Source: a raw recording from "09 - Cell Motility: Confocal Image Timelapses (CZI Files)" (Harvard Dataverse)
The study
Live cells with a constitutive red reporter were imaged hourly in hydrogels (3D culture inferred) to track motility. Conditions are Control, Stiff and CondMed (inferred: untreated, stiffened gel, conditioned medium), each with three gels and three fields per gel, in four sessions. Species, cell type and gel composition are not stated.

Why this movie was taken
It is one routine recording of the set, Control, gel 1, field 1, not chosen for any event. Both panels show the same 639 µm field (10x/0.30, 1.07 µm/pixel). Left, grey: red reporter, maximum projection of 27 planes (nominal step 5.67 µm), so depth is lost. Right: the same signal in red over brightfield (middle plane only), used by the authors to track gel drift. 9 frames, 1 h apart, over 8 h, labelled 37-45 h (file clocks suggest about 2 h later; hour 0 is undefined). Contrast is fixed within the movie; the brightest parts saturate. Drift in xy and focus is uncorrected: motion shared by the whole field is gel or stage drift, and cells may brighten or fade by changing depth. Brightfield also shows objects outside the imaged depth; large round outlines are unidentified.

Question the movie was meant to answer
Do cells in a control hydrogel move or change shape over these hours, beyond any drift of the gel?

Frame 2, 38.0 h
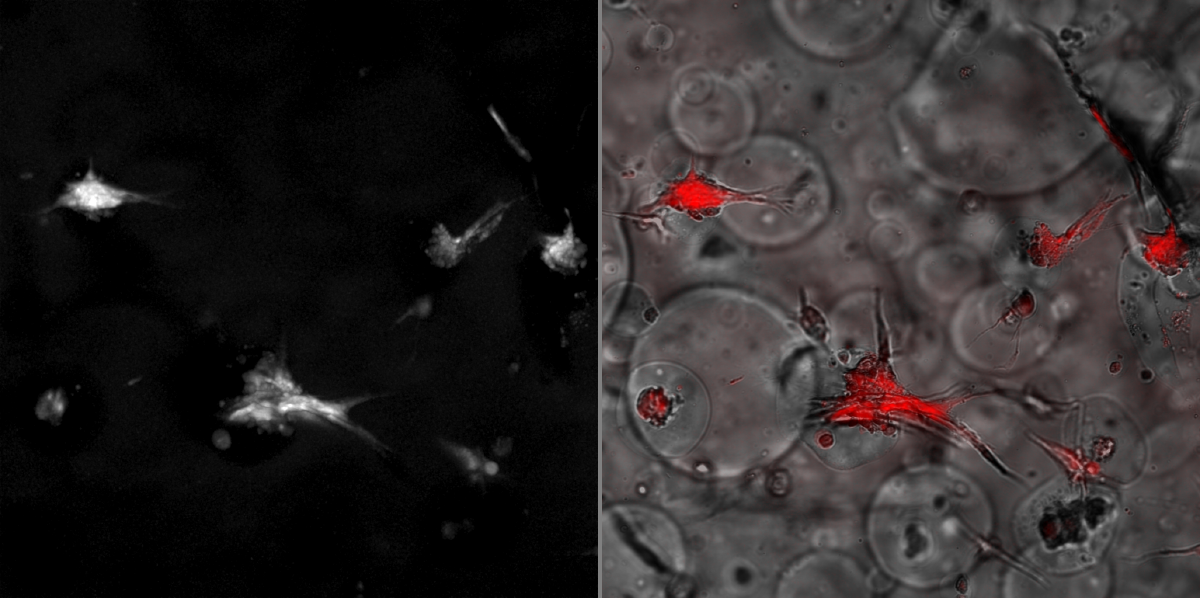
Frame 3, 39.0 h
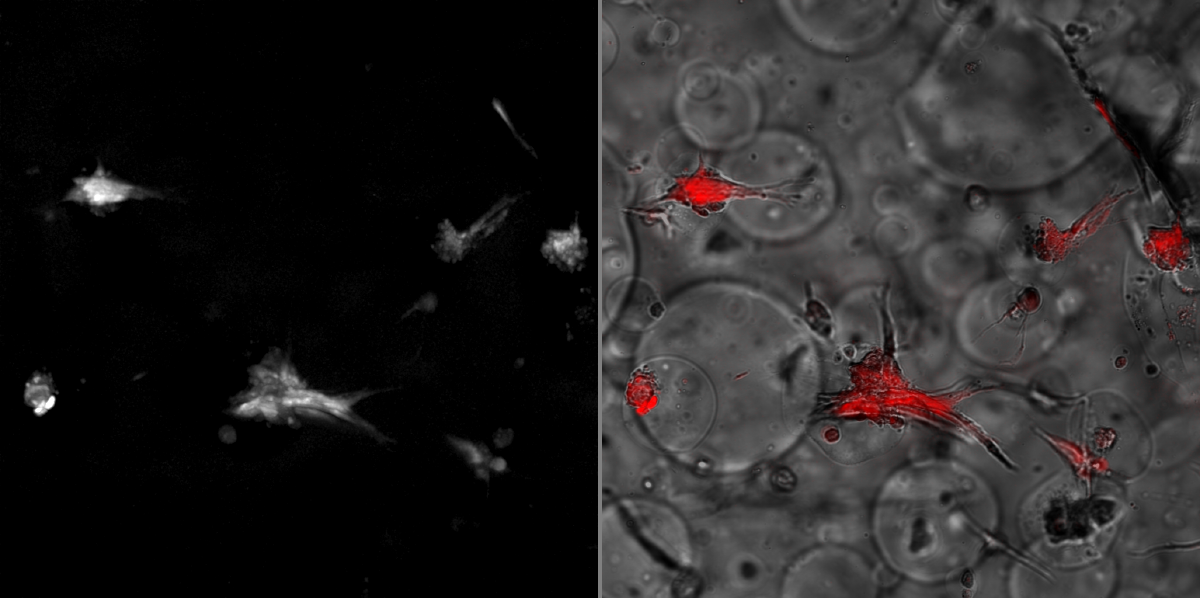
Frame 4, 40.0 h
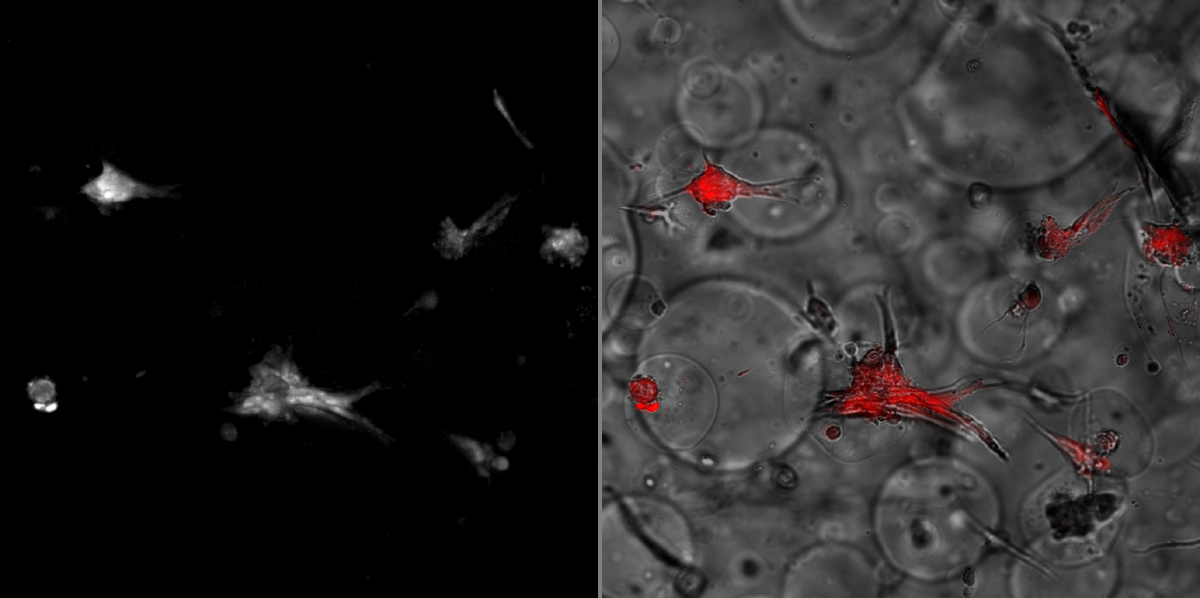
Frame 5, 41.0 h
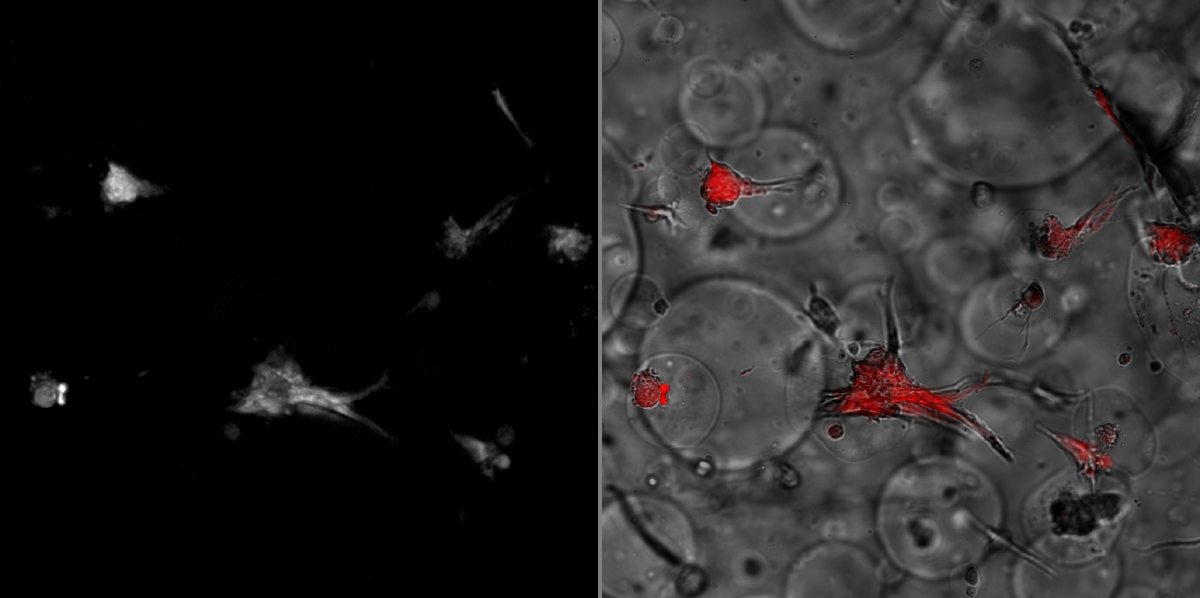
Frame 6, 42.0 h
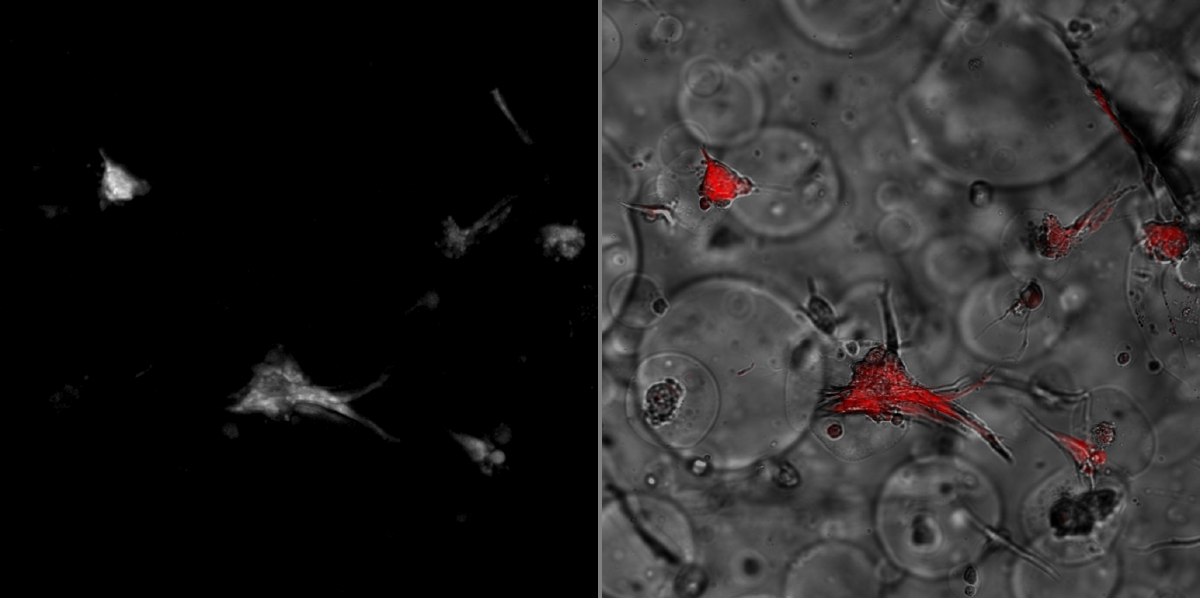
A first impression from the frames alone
The spindle cell retracts from a dim neighbour after apparent contact, shifts away, and later probes on the far side. Seen: a faintly labelled, branched cell not discussed in the notes lies beyond one end of the spindle. At 38-39 h the spindle's thin process ends within roughly 10 µm of it in projection. That end draws in at 40-41 h, the body shifts the opposite way, and the new thin process at 44-45 h comes from the far corner. Established: fibroblast-like cells can show contact inhibition of locomotion, with contact, local collapse and repolarisation away. Inference: this sequence resembles that response, slowly and in 3D. Against it, the far process also shortens at 41 h, which suggests general contraction, and contact in depth is not shown.

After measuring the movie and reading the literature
Cell draws in both arms; avoidance unproven
One elongated cell in a gel pulled in the arm that ran to a neighbouring cell and then its opposite arm too, and regrew the opposite arm where it had been before, which looks more like general letting-go and contraction than proven avoidance of the neighbour.

Two tests the idea needs come first. Whether the process touched the neighbour in depth cannot be tested, because the red stack was projected. Whether the cell truly moved away came out mostly against: the centroid shifts 16 µm, but the right side of the body advances only about 10 µm for an hour or two and returns, net zero, while the left side is lost.

What is seen, in one cell: at 38-40 h a left process runs, in projection, right up to a faint branched stationary object with weak red signal, probably a cell. At 40 h the body edge has drawn in and a thin tether remains; at 41 h it is gone. The cell shortens from about 70 to 47 µm. The right arms, present since 37 h, are then withdrawn by 43 h, and one regrows from the same corner at 44-45 h. The later process is therefore a return, not a first turn to the far side. The neighbour does not visibly recoil and no arrival is seen.

Could the data handling produce this? Projection could create the apparent contact. It is unlikely to create the loss of both arms, which is plain in single-plane brightfield beside structures that stay sharp; drift is corrected and agrees locally to about 1 px. Red dimming at 41-42 h and refocus at 37-39 h limit the finer claims.

Against my own reading: the end that let go first is the one at the neighbour; the right arm does not lengthen beforehand in red, so a cell pulling itself forward is not shown; the full sequence appears in 0 of 5 other movies. For it: processes withdraw with no neighbour seen at the tip in 2 of 5 movies, and 3 of 4 close cell-cell arrangements noted stayed together. These are unblinded counts by eye, not rates, and the Stiff movie could not be scored.

Contact inhibition requires contact, local arrest, repolarisation and separation (PMC4761371). Here only closeness, local withdrawal and separation are seen. Loss of hold and contraction is simpler; release of a rear end by fibroblasts in synthetic gel is known (PMC3857815). The record holds no analysis of this event and no paper was found. The 27-plane stack and release scored at touching versus free ends across all fields would decide.

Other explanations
1. Contact inhibition of locomotion, about 20%. For: process meets neighbour in projection at 38-40 h; both fairly sharp in one brightfield plane; that end collapses; a 10 µm transient advance the other way; process afterwards only on the far side and top. Against: far process pre-existed and collapsed too; no net advance; no arrival seen, close at 37 h; neighbour body does not visibly recoil; 3 of 4 close arrangements noted stayed together. The deciding test, depth contact, cannot be run on a projection.

2. Stress, light exposure or a pre-division state as the cause of contraction, about 10%. For: both ends shorten; blebs. Against: blebs from 37 h; cell never becomes round or divides; process regrows at 44-45 h.

3. Drift, focus or dimming artefact, about 5%. For: red dims field-wide at 41-42 h; focus changes over 37-39 h. Against: brightfield shows processes vanish at 41-43 h while neighbouring structures stay sharp; local drift matches global.

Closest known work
PMC3857815 (opened, passages only): nearest. Human dermal fibroblasts in degradable PEG hydrogel, 10 min per frame; elongation, attachment, body translocation, rear release (text and Figure 3A caption; figure not seen). Same: multipolar cell in a 3D gel releasing an end. Differs: here no net translocation, both ends withdraw and one regrows, a neighbour lies at the released end, cell type unknown.

PMC4761371 (opened, passages only): review of contact inhibition; contact, protrusion inhibited there, new protrusions away, separation; single cells mainly on 2D. Same: near-contact, collapse, separation. Differs: far protrusion predates release and collapses; depth contact unproven.

PMC10165398 (search result opening only): partial loss of adhesion triggers interphase rounding with retraction fibres. Similar contraction; here rounding is partial.

PMC5988567, PMC4552721 (search result openings only): neural crest contact inhibition with adhesion and force changes; not measured here.

Left as new: only this one sequence beside a neighbour.

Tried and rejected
Reading the 16 µm centroid change as translocation: rejected after a check. Lengthening of the right arm before release, which I first took from brightfield by eye: withdrawn, since red does not show it and focus changed. Low-threshold left red tip: merged with the neighbour at 38 h. Difference-based right tip at 37-38 h: contaminated by refocus. Neighbour patch correlation: fell early with refocus, not used as a response. Automatic lengths in other movies: fading and edge cells give false shortening, not used as a rate. First drift script failed and was rerun.

